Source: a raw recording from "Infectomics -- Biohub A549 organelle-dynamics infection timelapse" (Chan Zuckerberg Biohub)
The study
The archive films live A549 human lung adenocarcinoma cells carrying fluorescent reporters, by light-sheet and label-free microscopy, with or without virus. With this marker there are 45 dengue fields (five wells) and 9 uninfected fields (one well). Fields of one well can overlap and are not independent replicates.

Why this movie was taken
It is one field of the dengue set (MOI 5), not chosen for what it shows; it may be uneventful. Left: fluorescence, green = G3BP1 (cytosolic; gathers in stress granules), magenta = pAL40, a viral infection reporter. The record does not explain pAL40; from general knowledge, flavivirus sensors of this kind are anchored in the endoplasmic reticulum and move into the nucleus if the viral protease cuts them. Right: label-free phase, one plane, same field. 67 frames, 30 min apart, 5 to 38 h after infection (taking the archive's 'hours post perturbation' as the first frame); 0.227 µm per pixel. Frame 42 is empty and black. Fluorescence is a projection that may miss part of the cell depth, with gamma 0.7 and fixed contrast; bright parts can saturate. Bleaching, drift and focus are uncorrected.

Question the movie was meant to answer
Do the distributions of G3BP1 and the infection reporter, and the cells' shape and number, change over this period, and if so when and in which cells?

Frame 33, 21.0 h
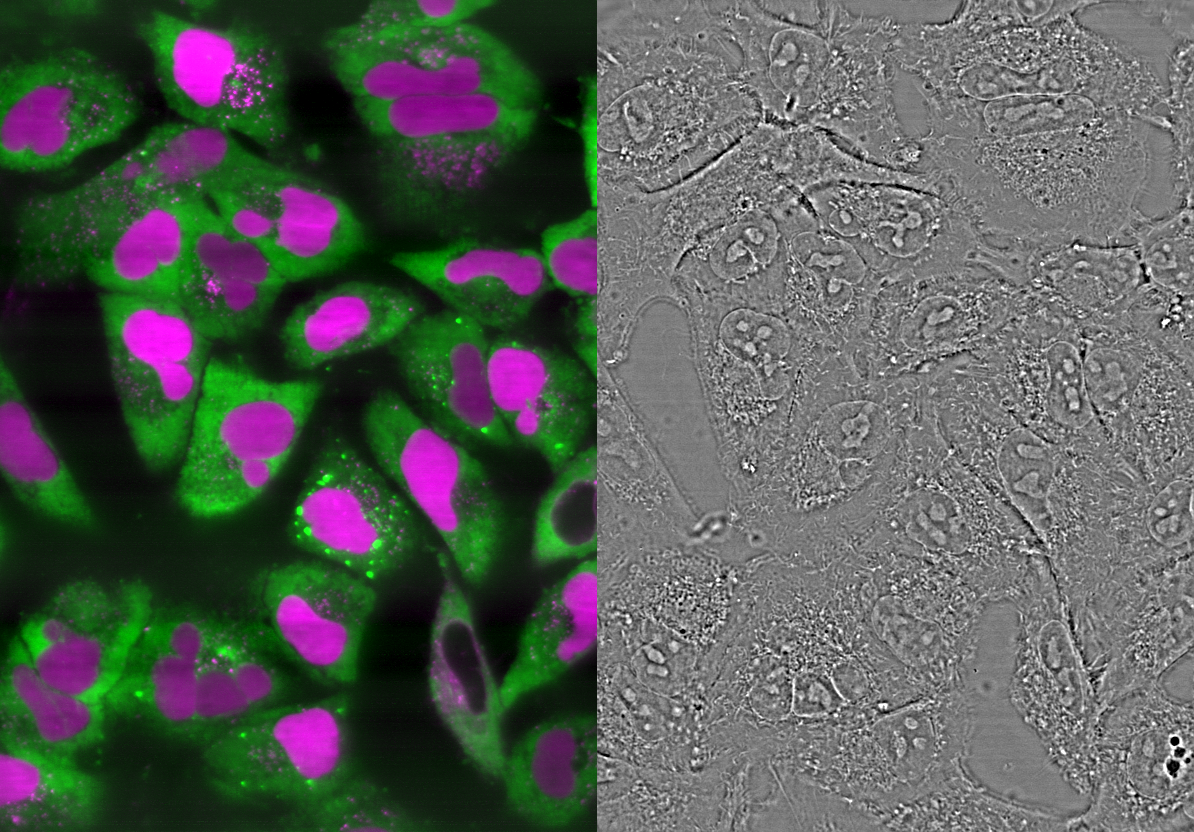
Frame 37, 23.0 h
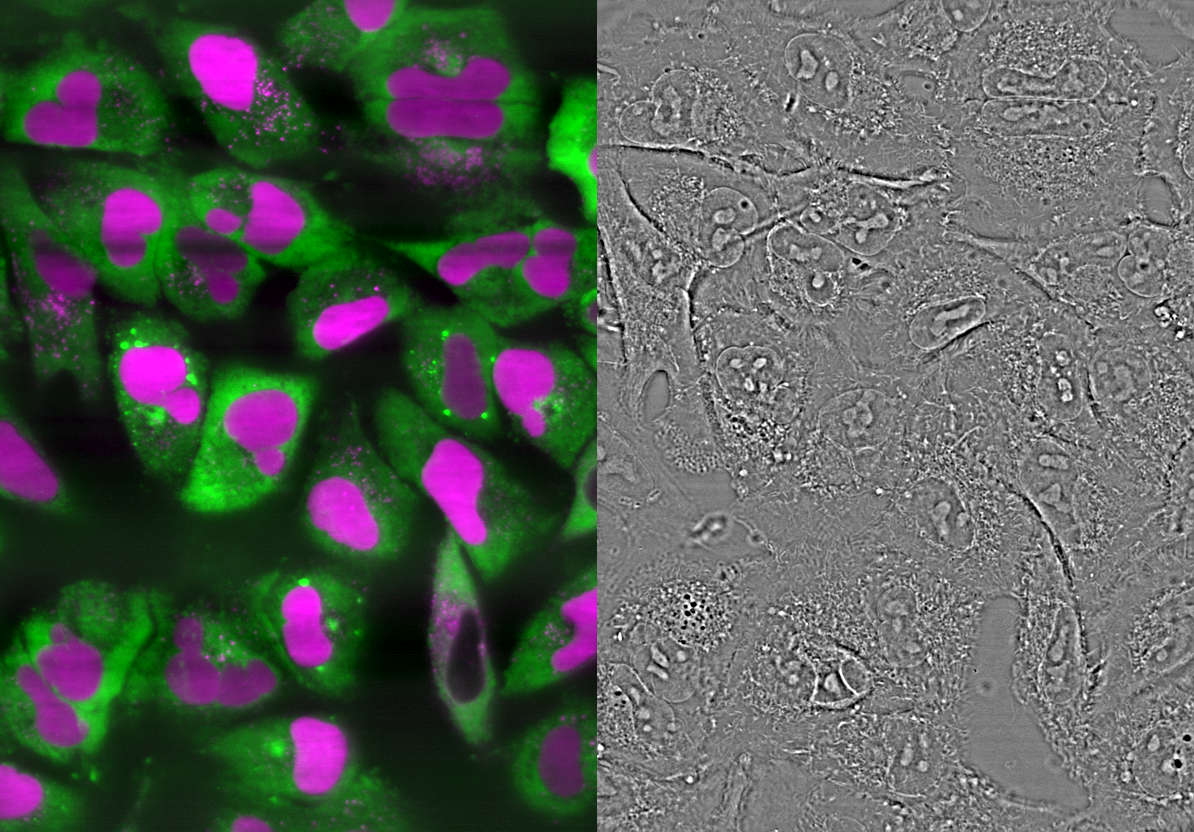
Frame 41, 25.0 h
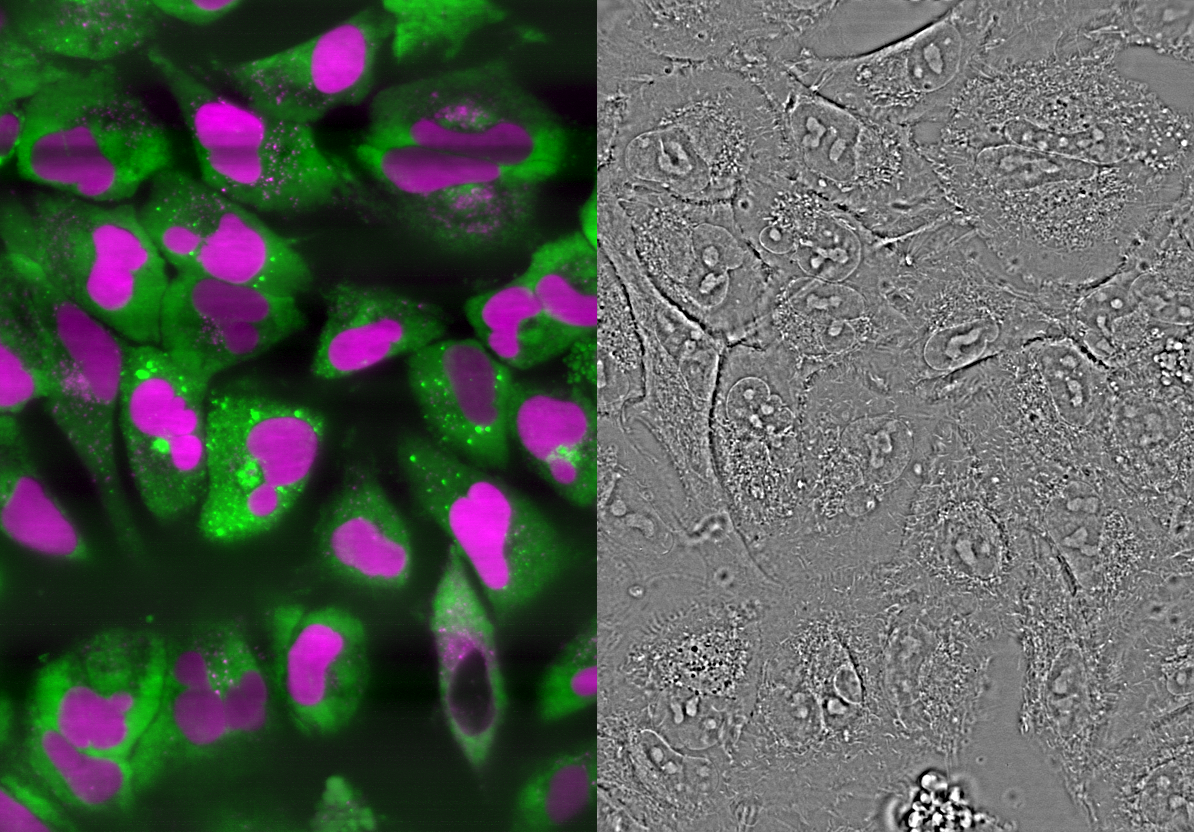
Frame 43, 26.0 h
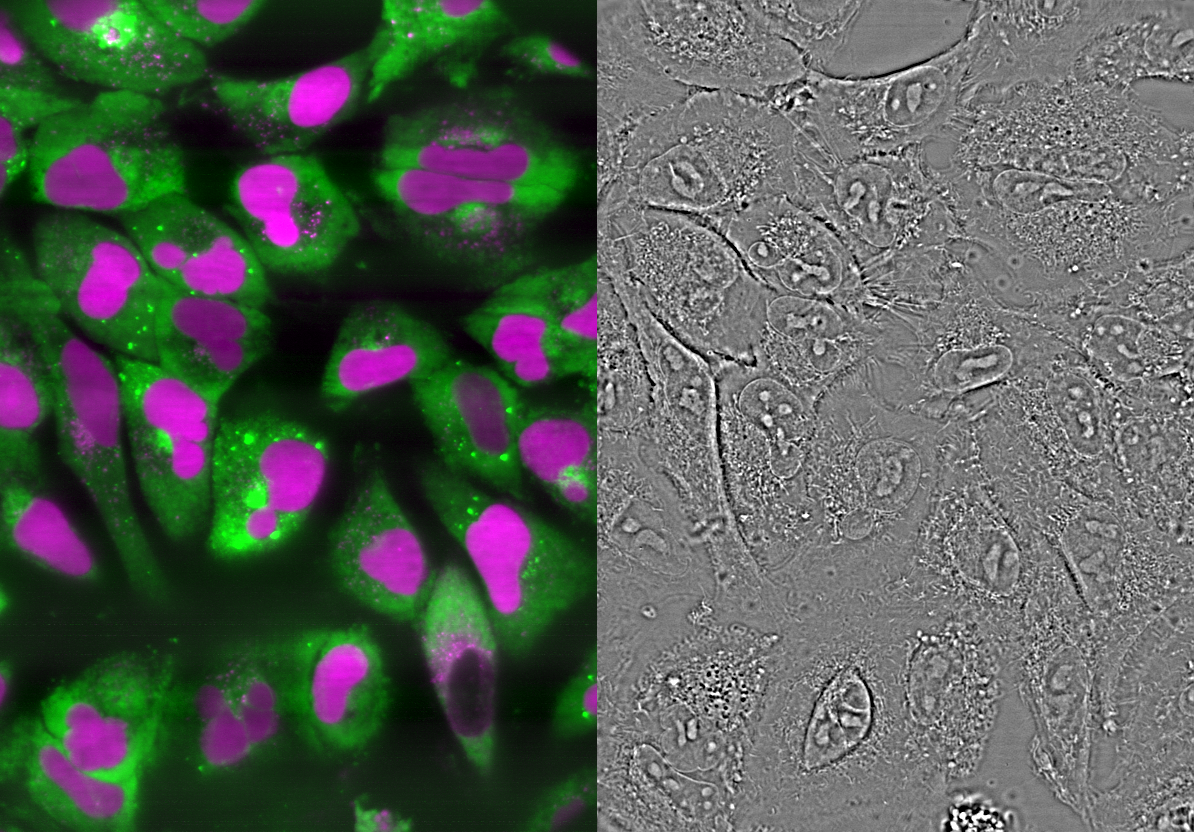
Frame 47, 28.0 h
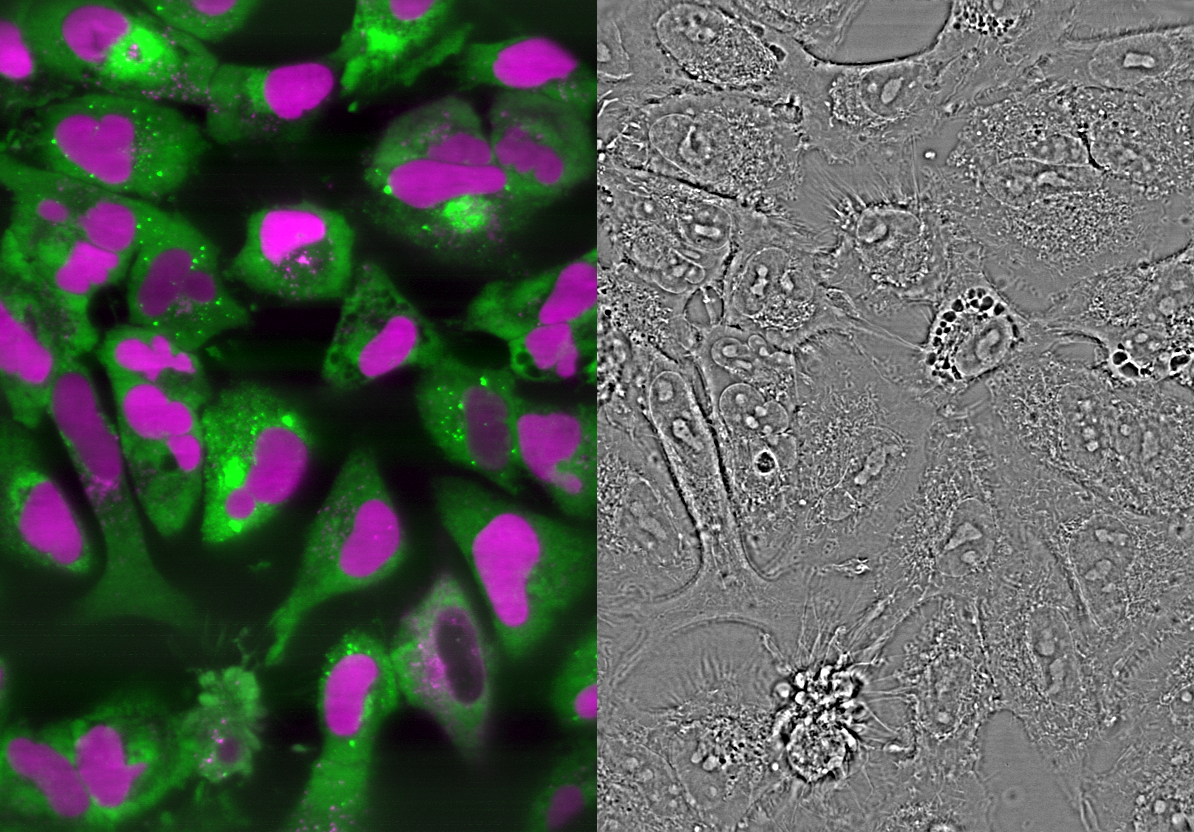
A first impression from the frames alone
A weakly reporter-positive cell keeps small G3BP1 foci for about 18 hours instead of cycling. Seen: this cell has scattered discrete G3BP1 foci in essentially every displayed frame from about 20 to 38 h, and its nuclear pAL40 stays well below that of the cell touching it. The cycling cells clear their granules within hours. The notes track these foci but do not treat them as a separate state. Inference: sustained translation arrest may be limiting viral protein (and reporter) production in this cell, so persistent granules and low reporter would be two sides of one restricted infection. Alternatives are low reporter expression, or foci that are not stress granules.

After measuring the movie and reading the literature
Lasting G3BP1 spots do not explain dim reporter
One cell in a dengue-infected culture keeps small G3BP1 spots for about 19 hours and has a dim infection reporter, but it was already dim before the spots appeared, and across 79 tracked cells lasting spots did not go with a dim reporter.

The cell is real and correctly described. Its cytoplasmic G3BP1 is smooth at frames 27-28, becomes grainy at frame 29 (19 h), and condenses into foci present in every inspected frame to 38 h. Its nuclear reporter stays about two- to four-fold below the touching neighbour's.

Tests the causal claim would need and that cannot be run here: a second granule marker, viral antigen, translation rate, and a per-cell uninfected control (no uninfected nucleus could be tracked long enough). What can be tested goes against it. In frames 24-28, before any visible foci, the nucleus was already at 0.22-0.34 while the neighbour was at 0.65-0.77. By hand tracing, the mother had one of the weaker reporter signals early on and the sister nucleus was as dim or dimmer. I infer a lineage-linked low reporter or late, weak infection. The two cannot be separated: the nuclear-to-cytoplasmic ratio was ordinary at frame 28 but below median at 24, 35 and 50, and the mother's reporter rose between frames 4 and 11.

Across 79 tracked cells in five infected wells, foci occupancy was unrelated to nuclear reporter (rho -0.06, p 0.58). Evidence leaning the other way: the main movie alone gives -0.45 (p 0.08, n 16), the share of high-occupancy cells falls from 0.35 to 0.20 over reporter quartiles, and the reporter slope falls at foci onset in 42 events. The last is nearly matched by foci-free controls (-0.019 vs -0.018, p 0.12), and the others are not significant. A modest effect could be missed.

Persistence is not unique to this cell: 24 of 79 tracks have an episode of 9 h or more, while 37 have two or more episodes, so a separate class is not shown. These counts are inflated by survivor selection and by ER puncta scored as spots (11-33% of nuclei at frames 18-30).

Could the display have made this? Projection can place foci over the nucleus, merge depths, or miss foci outside the imaged depth, so counts and the exact onset are approximate. It is unlikely to make bright foci recur in one cell through about 37 frames while they were absent before. Gamma was undone from 8-bit values, so low levels are coarse; the neighbour's nuclear medians were not saturated. Bleaching, turnover or dilution lowers both channels and may add to the late fall.

No source paper exists. The nearest paper opened, PMC5225315, reports suppressed granules in dengue-infected Huh7 and efficient viral protein synthesis despite host arrest. What is left as new is modest: lasting G3BP1 foci in some A549 cells of infected fields. Observation confirmed; causal reading not supported.

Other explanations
1. Foci-linked translation arrest lowers the reporter (original). For: in this cell the reporter rises to frame 28 and falls from 29, when foci appear, ending at 24% of peak vs about 35% in the neighbour; in 42 onset events the slope falls (median -0.001 to -0.021 per frame, p 0.0004); main movie alone rho -0.45 (p 0.08, n 16). Against: dimness precedes the foci; no relation in 79 cells; foci-free controls at matched times change almost as much (-0.018 vs -0.019, p 0.12). Arrest without visible foci, or a contribution to the later fall, is not excluded. About 15%.
2. Late or weak infection of this lineage. For: mother unconverted at 12 h while several neighbours had converted; low nucleus-to-cytoplasm ratio at frame 24. Against: little ER reporter in the mother at 5-7 h, before conversion. Included in the 75% above; antigen staining needed to split it from low expression.
3. Foci are not stress granules (other bodies or aggregates holding G3BP1). No second marker, so not tested. About 25%, independent of 1 and 2.
4. Imaging artefact. Green foci after frame 29 do not coincide with magenta puncta. Uninfected reporter falls 0.23 to 0.12 and G3BP1 0.34 to 0.23, so bleaching, turnover or dilution can add to the late fall. As a source of the early difference or of the foci: about 3%.

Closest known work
Nearest opened: PMC5225315 (passages read). Dengue and Zika infection: host translation is repressed, also in A549, viral protein synthesis stays efficient, stress granules suppressed and none detectable in dengue-infected Huh7; it cites earlier work as finding few, sporadically oscillating granules in Huh7. Same: dengue and granules over infection. Differs / left as new: single-cell G3BP1 foci over 33 h in A549, lasting at least 9 h in 24 of 79 tracked cells. It also weakens the premise that arrest would limit viral protein.
PMC3873964 (Ruggieri 2012), NOT opened; known here only as reference 56 of that paper, whose title reports oscillating translation and stress granules in virus infection.
PMC6613768 (passages read): Zika limits arsenite-induced granules, a minority of infected cells has them; fixed cells, no persistence.
PMC9640912 (passages read): dengue-protease reporter moving from ER to nucleus from about 8 h; same reporter principle, no G3BP1 in the passages read.
PMC13497286 (opening only): virus-specific granule differences; not opened, may overlap.

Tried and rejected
First segmentation script gave no output and first tracker failed with 3 tracks; not used. The relaxed tracker gave 79 tracks; it requires at least 22 observations and survival past frame 50, which favours surviving cells and lasting foci, and many tracks start at frames 41-42. Very dim or unconverted nuclei are lost, so a relation confined to them is not excluded. The index cell was tracked automatically only to frame 53, then hand-anchored.
Event-aligned slope: raw p 0.0004, not distinct from matched foci-free controls, p 0.12. Pre-onset reporter vs later persistence: rho -0.14, p 0.47, n 28. Occupancy vs early reporter: -0.03, n 21. Highest-occupancy cells (0.7 or more, n 22) had median late reporter 0.38 vs 0.42 in others, p 0.18; share at 0.7 or more falls over reporter quartiles 0.35, 0.30, 0.25, 0.20: a weak trend in the original direction, not significant. Occupancy vs G3BP1 level: +0.23, p 0.04, so foci detection may depend partly on G3BP1 brightness. Cells and fields of a well are not independent.

